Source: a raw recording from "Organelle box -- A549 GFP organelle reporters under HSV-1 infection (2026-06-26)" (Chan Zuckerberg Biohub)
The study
Live human A549 lung adenocarcinoma cells, each well carrying one GFP-tagged organelle marker, are left uninfected or given mCherry-tagged herpes simplex virus 1 (HSV-1) at MOI 3 and imaged on a spinning-disk confocal.

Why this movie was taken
It is one of 32 infected fields (wells B2, C2) with this marker, alongside 9 uninfected fields (well A2), collected to follow organelles with and without virus; it was not chosen for what it shows. Top left: GFP-H2BC21, a chromatin marker, as a maximum projection that may not span the cells' whole depth. Top right: label-free phase reconstructed from brightfield, one plane. Bottom left: viral mCherry, which fills infected cells, one plane. Bottom right: Hoechst (DNA), one plane. Seven frames, at 0, 3, 6, 9, 12, 15 and 18 h after virus was added; 0.352 µm per pixel. Cells can move, divide or detach unseen between frames. Fluorescence has fixed contrast and gamma 0.7, and the brightest parts can saturate; bleaching, drift and focus are uncorrected. Fields of one well may overlap.

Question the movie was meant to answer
Do chromatin, DNA staining, cell shape and viral mCherry signal change over 18 h after virus is added, and if so when and in which cells?

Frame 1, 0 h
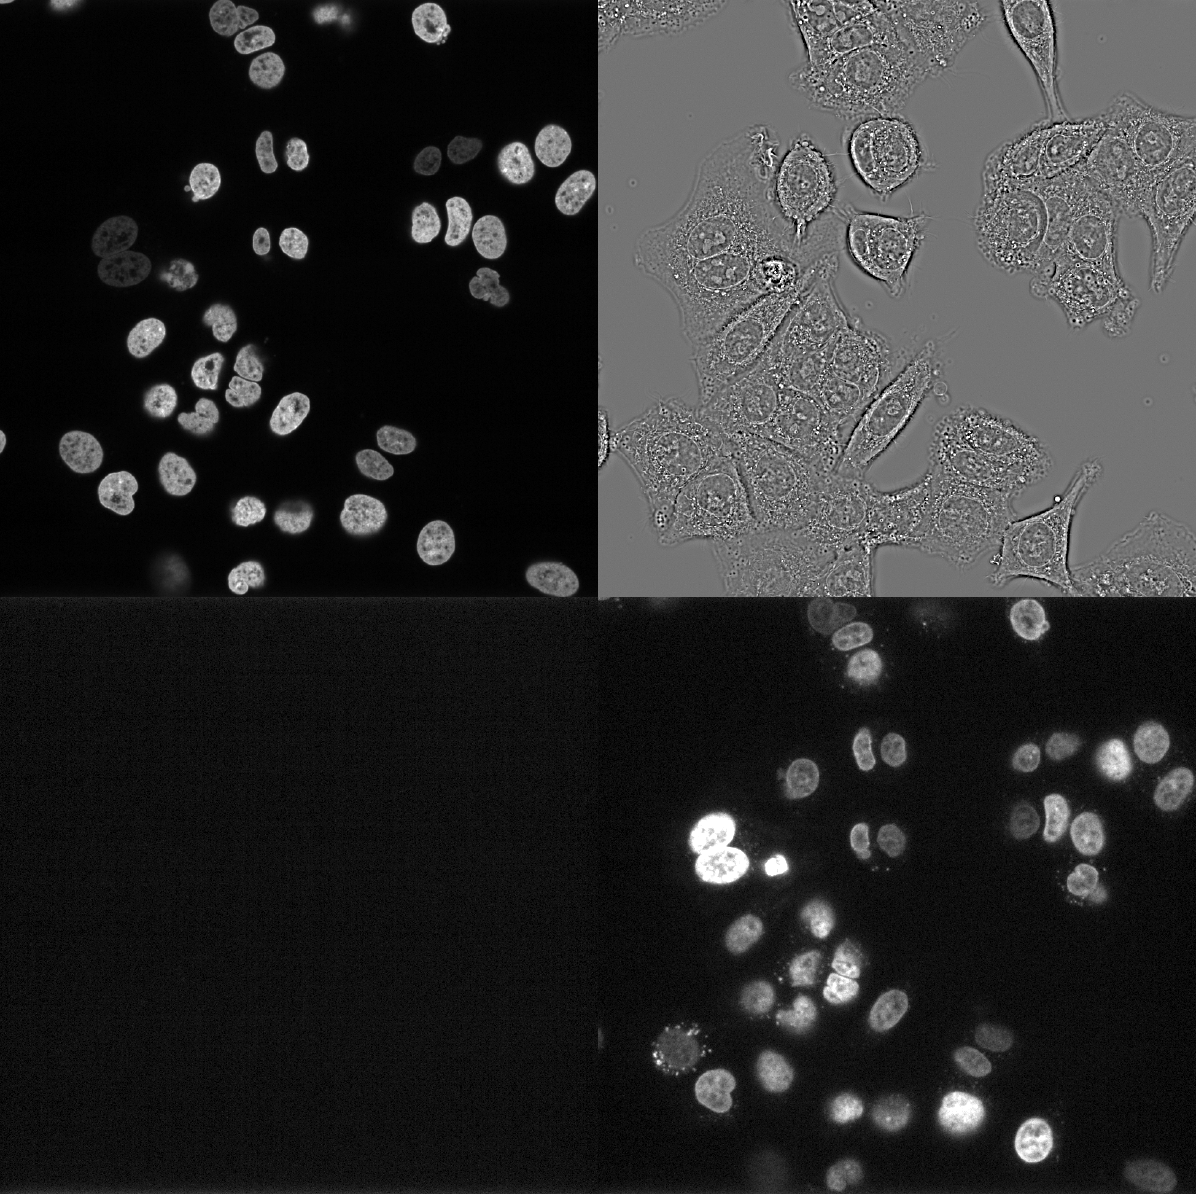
These A549 cells are lung adenocarcinoma epithelium, growing as flat, adherent islands with some spindle-shaped or more compact cells at their edges. GFP-H2BC21 is incorporated into nucleosomes and reports how chromatin is arranged, while Hoechst reports DNA independently of the transgene. HSV-1 is known to deliver its genome through nuclear pores and to replicate in nuclear compartments that push host chromatin toward the envelope. The experiment asks whether and when that happens here, and in which cells. At MOI 3, random delivery would give about 95% of cells at least one infectious particle, though not in synchrony.

At 0 h the cells show no sign of viral gene expression: mCherry is at background everywhere, as expected before the virus has had time to express its reporter. Most nuclei are in interphase, with finely mottled chromatin spread throughout and gaps where nucleoli exclude it; several are lobed or indented, common in this cancer line.

The cells already differ before infection can act. Two large neighbouring nuclei hold little GFP-H2B but stain very strongly with Hoechst, so they probably express the transgene weakly and have high DNA content or dye uptake. Beside them, a shrunken, granular cell with compact, Hoechst-bright DNA is probably dying, too early to blame on the virus.

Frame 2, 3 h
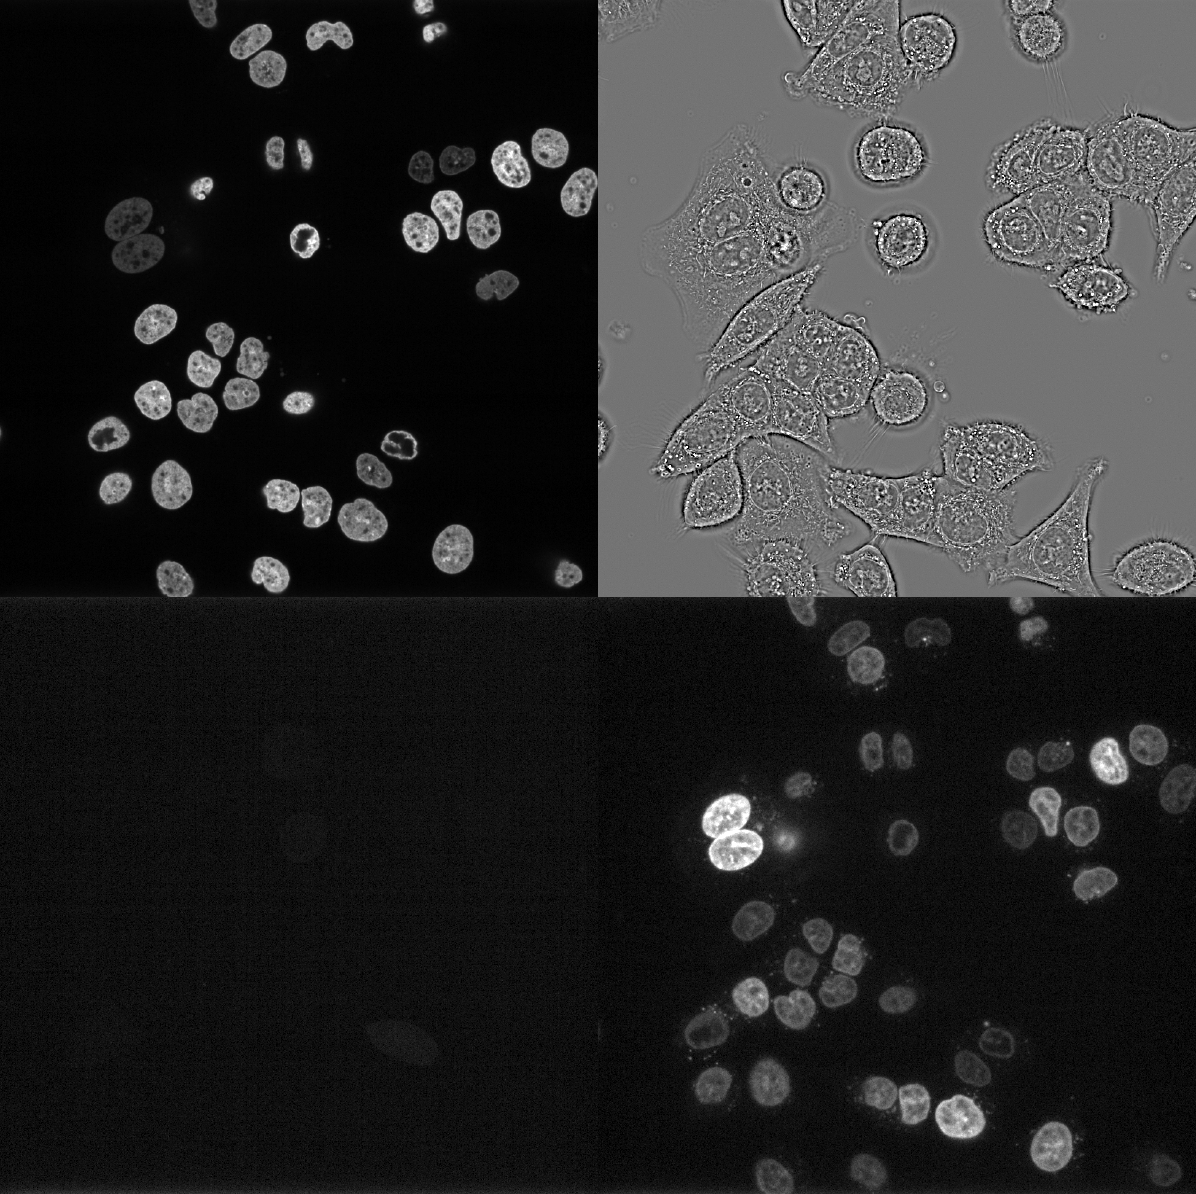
Infection has now become visible in a few cells, and their nuclei are already reorganising. Very faint mCherry, just above background, fills about four cells, so viral gene expression is starting unevenly; onset is known to vary by more than 3 h between HSV-1-infected cells (PMC5671993). In three of them, a rounded cell in the upper middle and two in the lower islands, GFP-H2B has retreated from a large, irregular central area into a rim or crescent, and Hoechst is dim there too. This is probably early viral replication compartments displacing host chromatin; enlarged nucleoli are less likely given the size of the cleared areas. The brightest of the three lies tight against a mottled nucleus, but its mCherry stops short of that nucleus, so the two are probably separate cells. The fourth, a rounded body with two uncleared nuclei, is brighter over one side and may also be two cells; reporter signal and chromatin displacement are not tightly coupled.

Several spread or spindle-shaped cells have also rounded up, some with smaller nuclei and none with clear mitotic chromosomes. Some lack detectable mCherry, but uninfected wells keep spreading, so rounding is probably an early effect of virus or inoculum. Most nuclei keep mottled chromatin. Their Hoechst dims broadly, as it does in uninfected wells, so this need not mean DNA loss.

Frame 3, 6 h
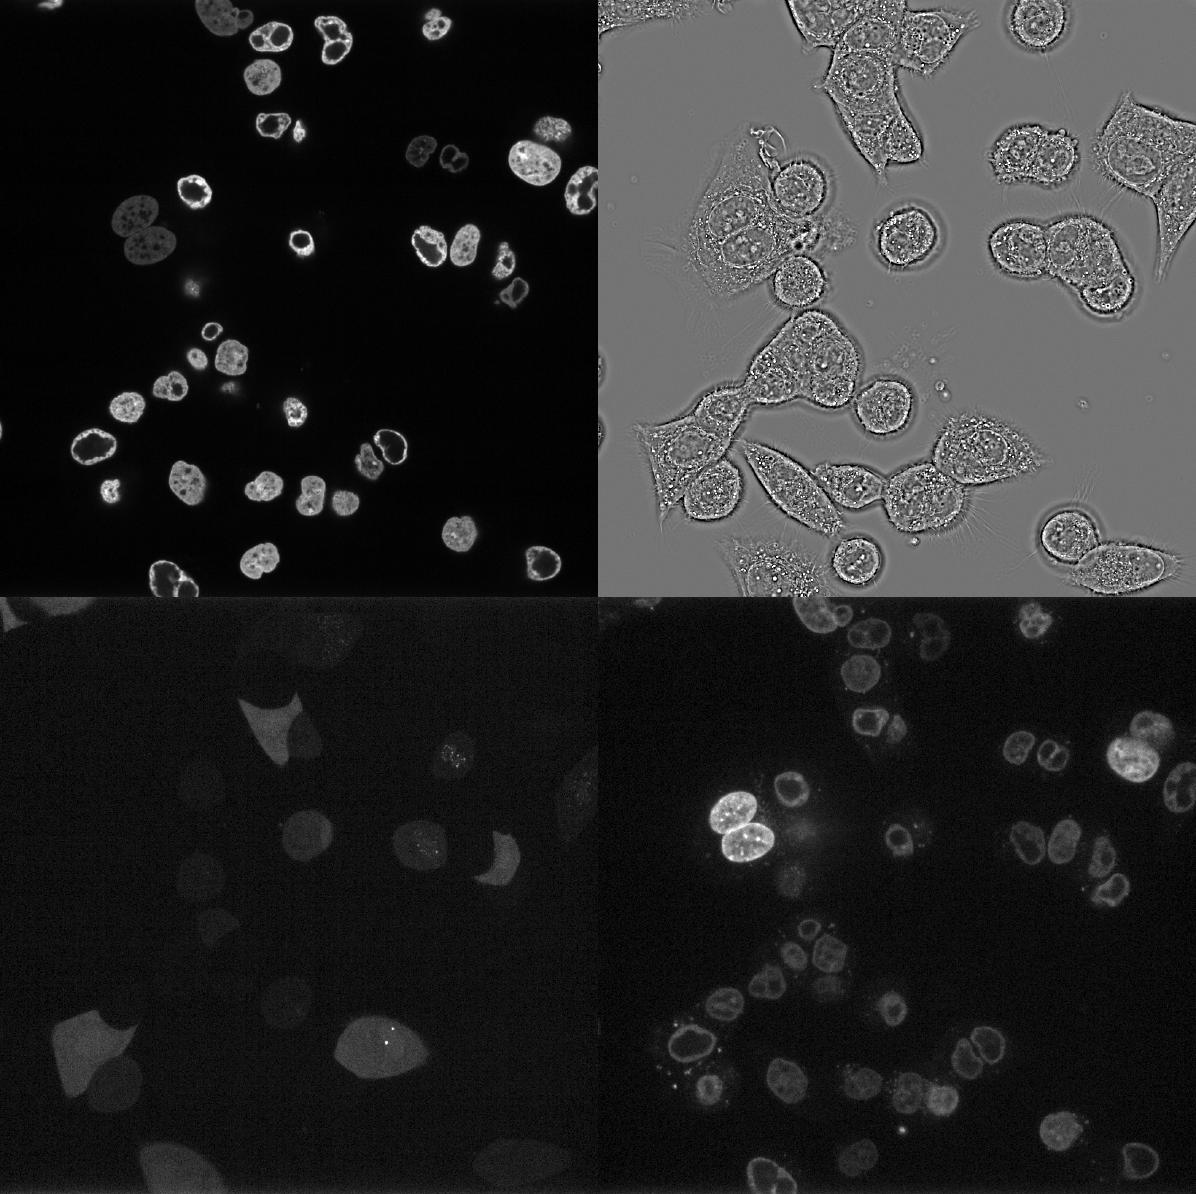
HSV-1 infection has moved from a few cells to roughly half the field (about 24 of 41 nuclei lie in mCherry), and their nuclei are being remodelled. In the advanced cells GFP-H2B is squeezed into a thin rim around one large clearing, and Hoechst shows the same rim. DNA therefore appears displaced along with histone, fitting growing replication compartments, from which histones are known to be excluded (PMC2374905). The expansion of clearings already present at 3 h makes nucleoli a poor explanation. In several of these cells mCherry has also formed its first fine puncta over the nucleus.

Most cells with clear mCherry now have a cleared nucleus, while most mottled nuclei, including the two large Hoechst-bright ones, lie where mCherry is at or near background. The loose coupling at 3 h may have been partly a timing lag. The bright cell whose mCherry stopped short of its mottled neighbour at 3 h now spans both nuclei at nearly one level, one hollow and one still largely filled. The two cells may have fused, which would explain why the second nucleus lags; the bright cell overlying its neighbour is the alternative.

More cells have rounded and islands have contracted, yet some of the brightest mCherry cells remain angular or spread, so rounding does not simply track reporter expression.

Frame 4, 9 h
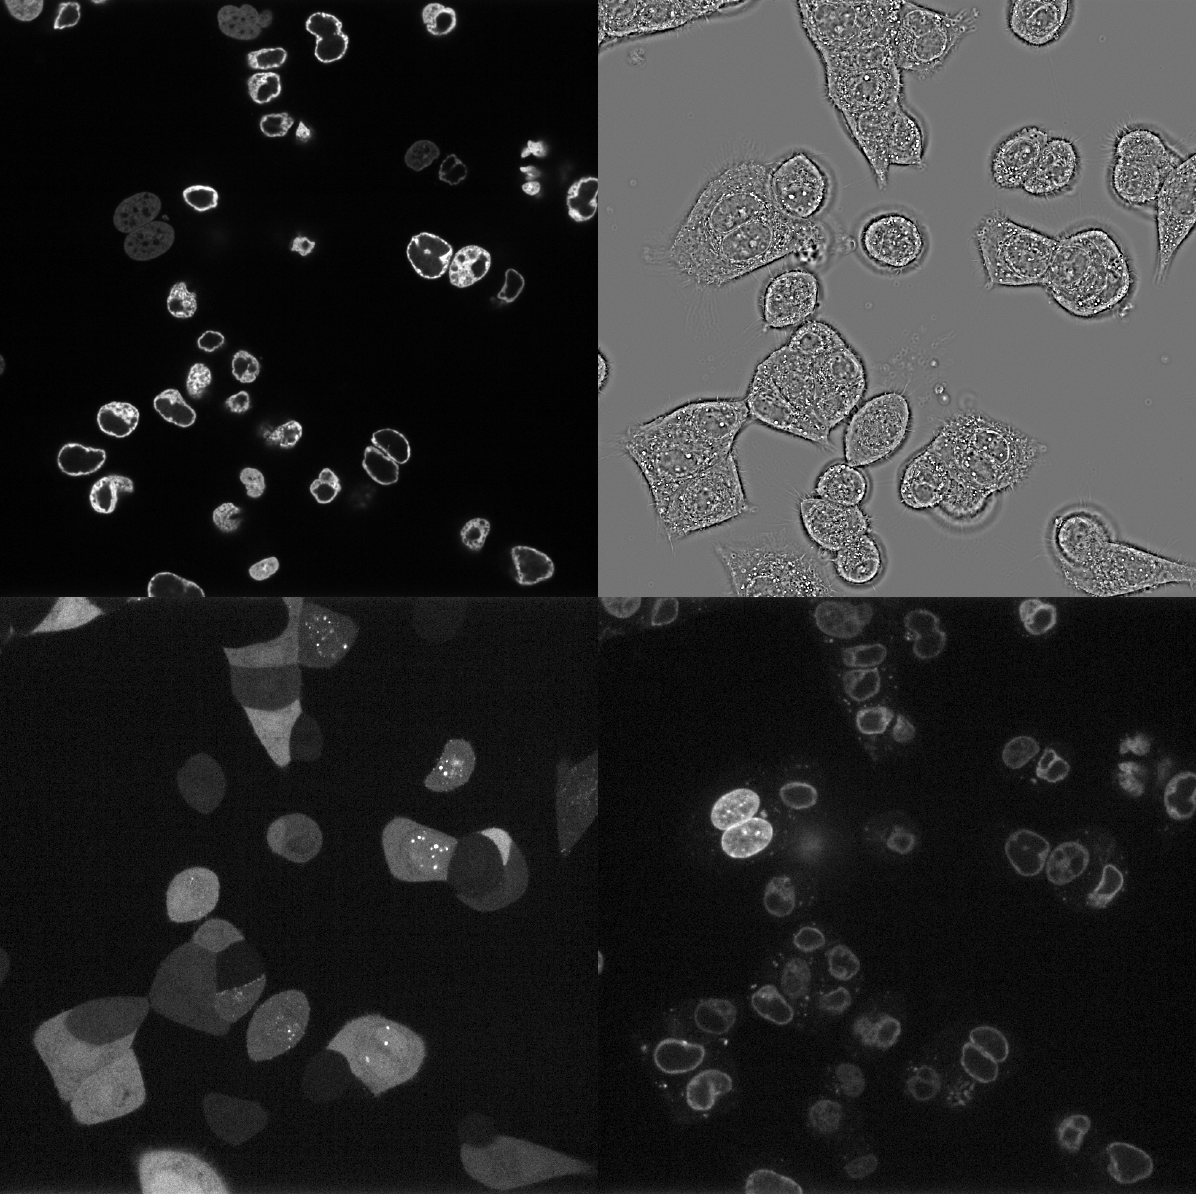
Infection now reaches most of the field: mCherry has risen in many previously dim cells, and GFP-H2B and Hoechst show most nuclei partly or fully cleared, as replication compartments probably keep expanding. In the bright two-nucleus cell the lagging nucleus is now hollow too, so it was late rather than resistant. A few cells stay mottled and without clear mCherry: the pair of large, weakly GFP-H2B nuclei, two rounded lower cells and one of the weakly labelled right-hand pair. One rounded cell, by contrast, has a hollow nucleus but little mCherry, so reporter level still predicts nuclear stage poorly.

The mCherry puncta first seen at 6 h are brighter and occur in more cells, many over cleared nuclei; these could be sites of viral protein accumulation or assembly, or reporter aggregates.

Several cells rounded at 6 h have spread or elongated again while gaining mCherry, so early rounding was partly reversible. One spread cell without clear mCherry did the opposite, rounding as its chromatin became separate clumps in two lobes. A second cell, beside the bright two-nucleus one, has also rounded up, with thready clumps of Hoechst and its GFP-H2B out of focus. Both could be abnormal mitosis or apoptotic fragmentation, indistinguishable at this interval.

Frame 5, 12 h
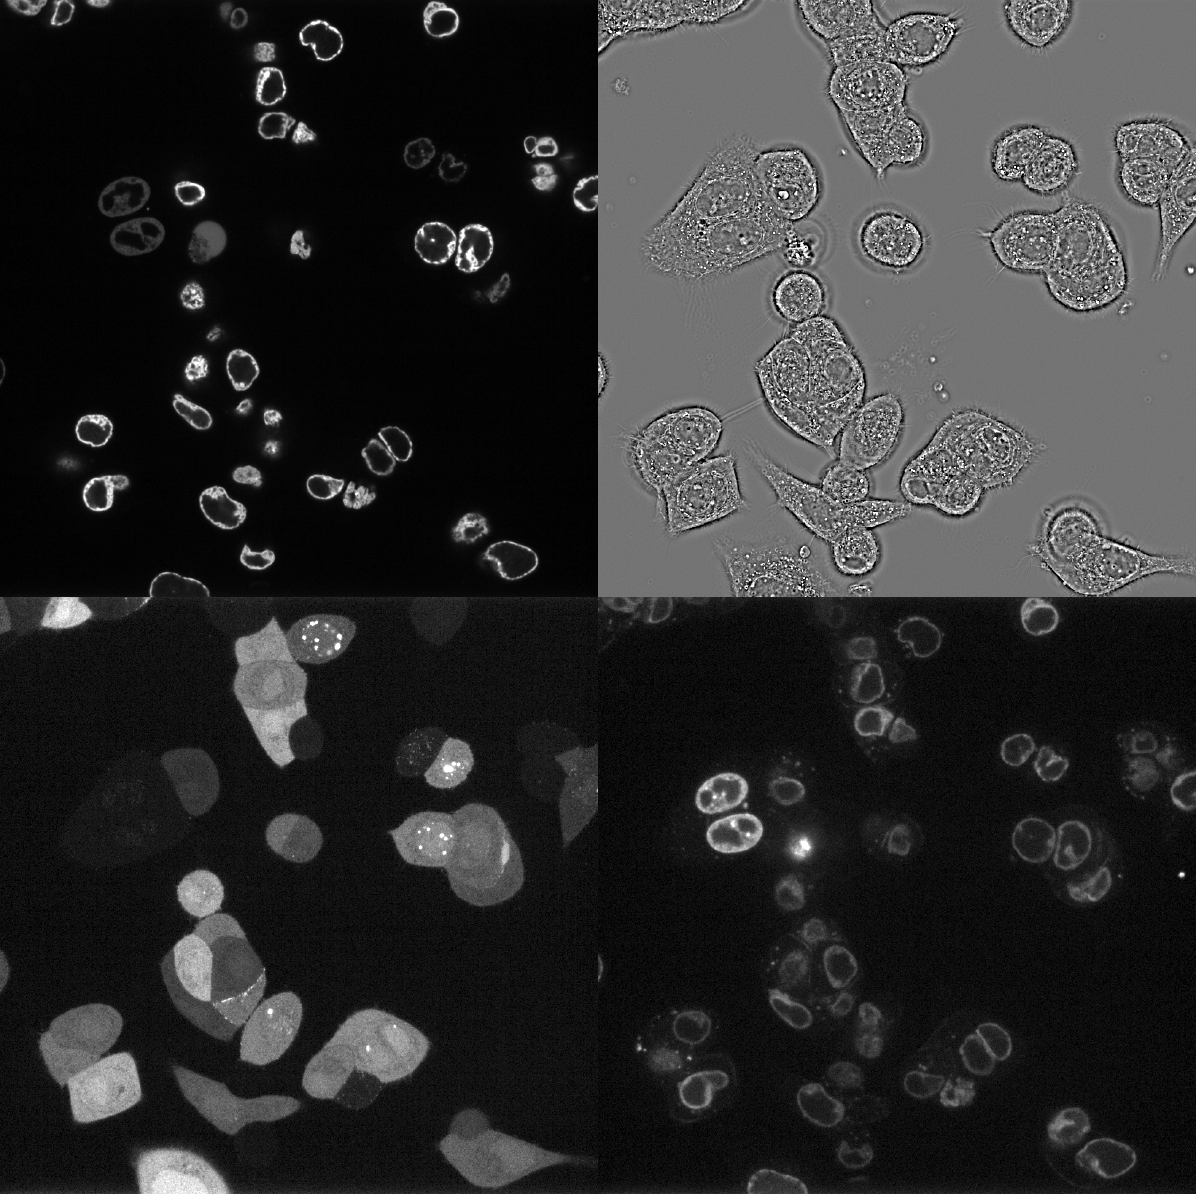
Infection is reaching the remaining holdouts, though not quite all of them. The two large, weakly GFP-H2B nuclei have gone from mottled to partly hollow, with Hoechst drawn into rims and clumps, while faint mCherry with fine puncta appears over both. They share one spread cell and cleared together. Two rounded lower cells have mCherry barely above background, yet one nucleus is hollow while the other is still filled, so clearing can precede clear reporter signal and this last cell lags behind even the large pair. Delayed virus entry or slower viral expression could explain such lateness.

Elsewhere mCherry keeps rising, and puncta in one upper-island cell are larger and brighter, so viral protein is probably accumulating or coalescing there. A beaded mCherry line along one cell-cell contact has strengthened. HSV-1 is known to direct particles to junctions for spread (PMC8704881), but this marker alone cannot identify virions.

The chromatin clumped in two lobes at 9 h now forms several small, partly hollow bodies in two adjoining, intact cell bodies with faint mCherry, favouring abnormal mitosis with micronuclei over apoptosis. The second clumped cell, beside the bright two-nucleus cell, is small and rounded with fragmented chromatin and faint mCherry. One rounded lower cell has become elongated as its nucleus cleared, while the lower-left island contracted, so shape changes still run both ways.

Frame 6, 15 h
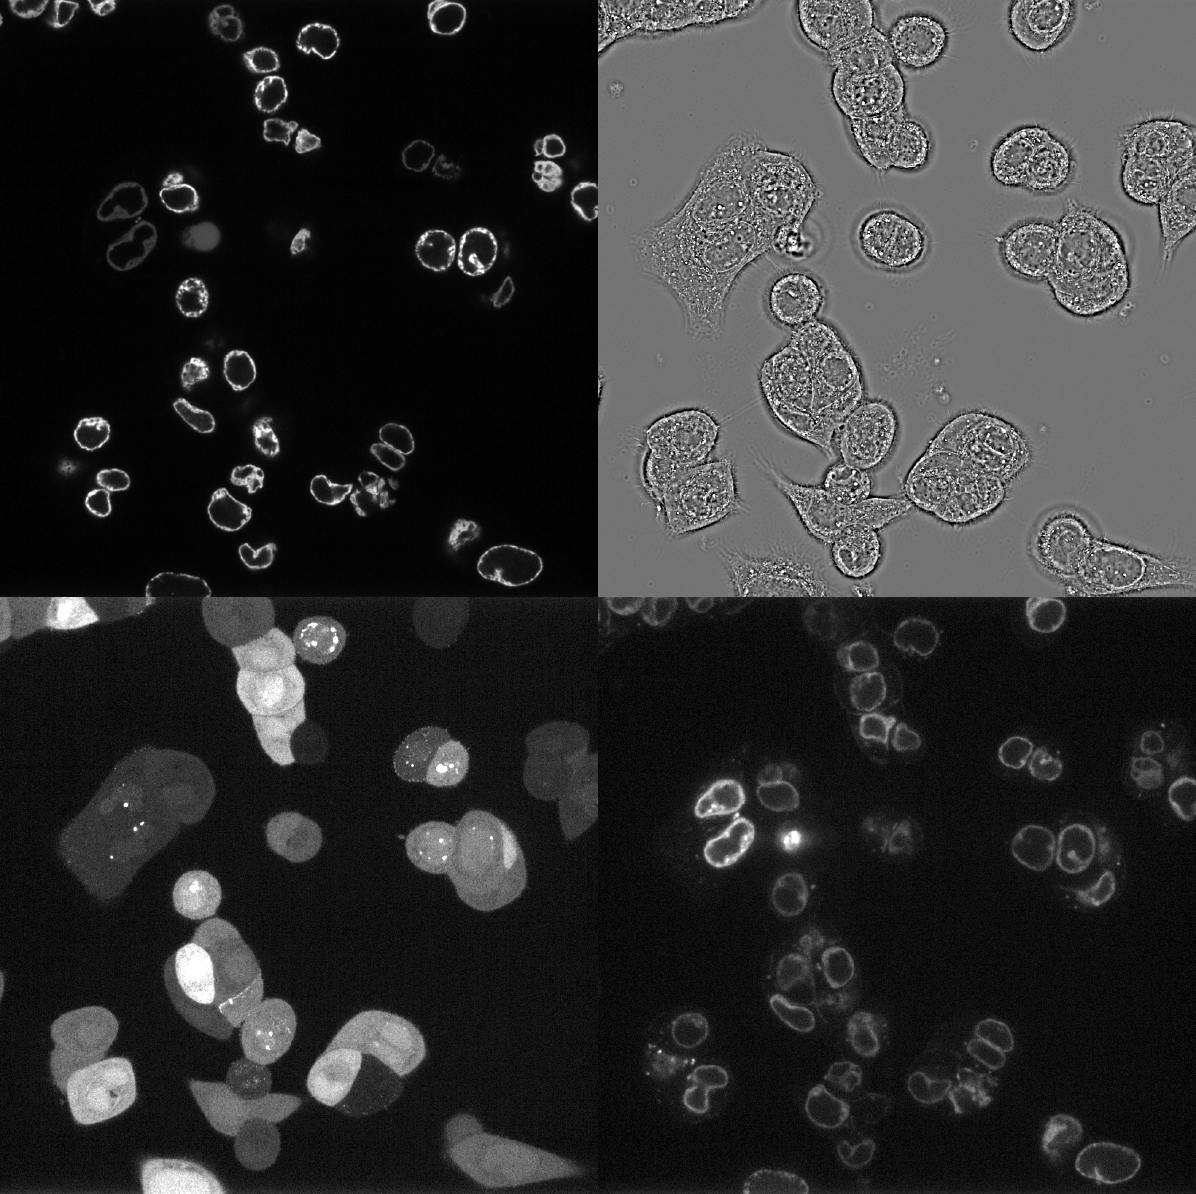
The late, large binucleate cell has probably fused with the compact cell beside it. At 12 h a sharp step in mCherry separated them, with roughly five times more signal above background in the compact cell. Now the step is gone and both bodies share one level, after a large rise in the dim partner and almost none in the brighter one. Mixing alone would have lowered the brighter cell, so continued synthesis must contribute. HSV-1 glycoproteins at the cell surface are known to drive such fusion, though matched expression in overlapping cells remains possible, and a fainter curved phase contour still borders the compact part. GFP-H2B stays bright in one nucleus and weak in the other two, as expected if it is held in chromatin. Those two nuclei are now thin-rimmed and indented, and the fine puncta over them have given way to a few brighter ones.

Elsewhere infection deepens unevenly. The last filled nucleus, in a rounded lower cell, has hollowed as its mCherry rose well above background. Several dim cells gained mCherry, some after their nuclei had cleared, and in the upper island's punctate cell, now rounded, spots are larger and probably coalescing. The fragmented-chromatin cell beside the bright two-nucleus cell has spread out again, disfavouring apoptosis there.

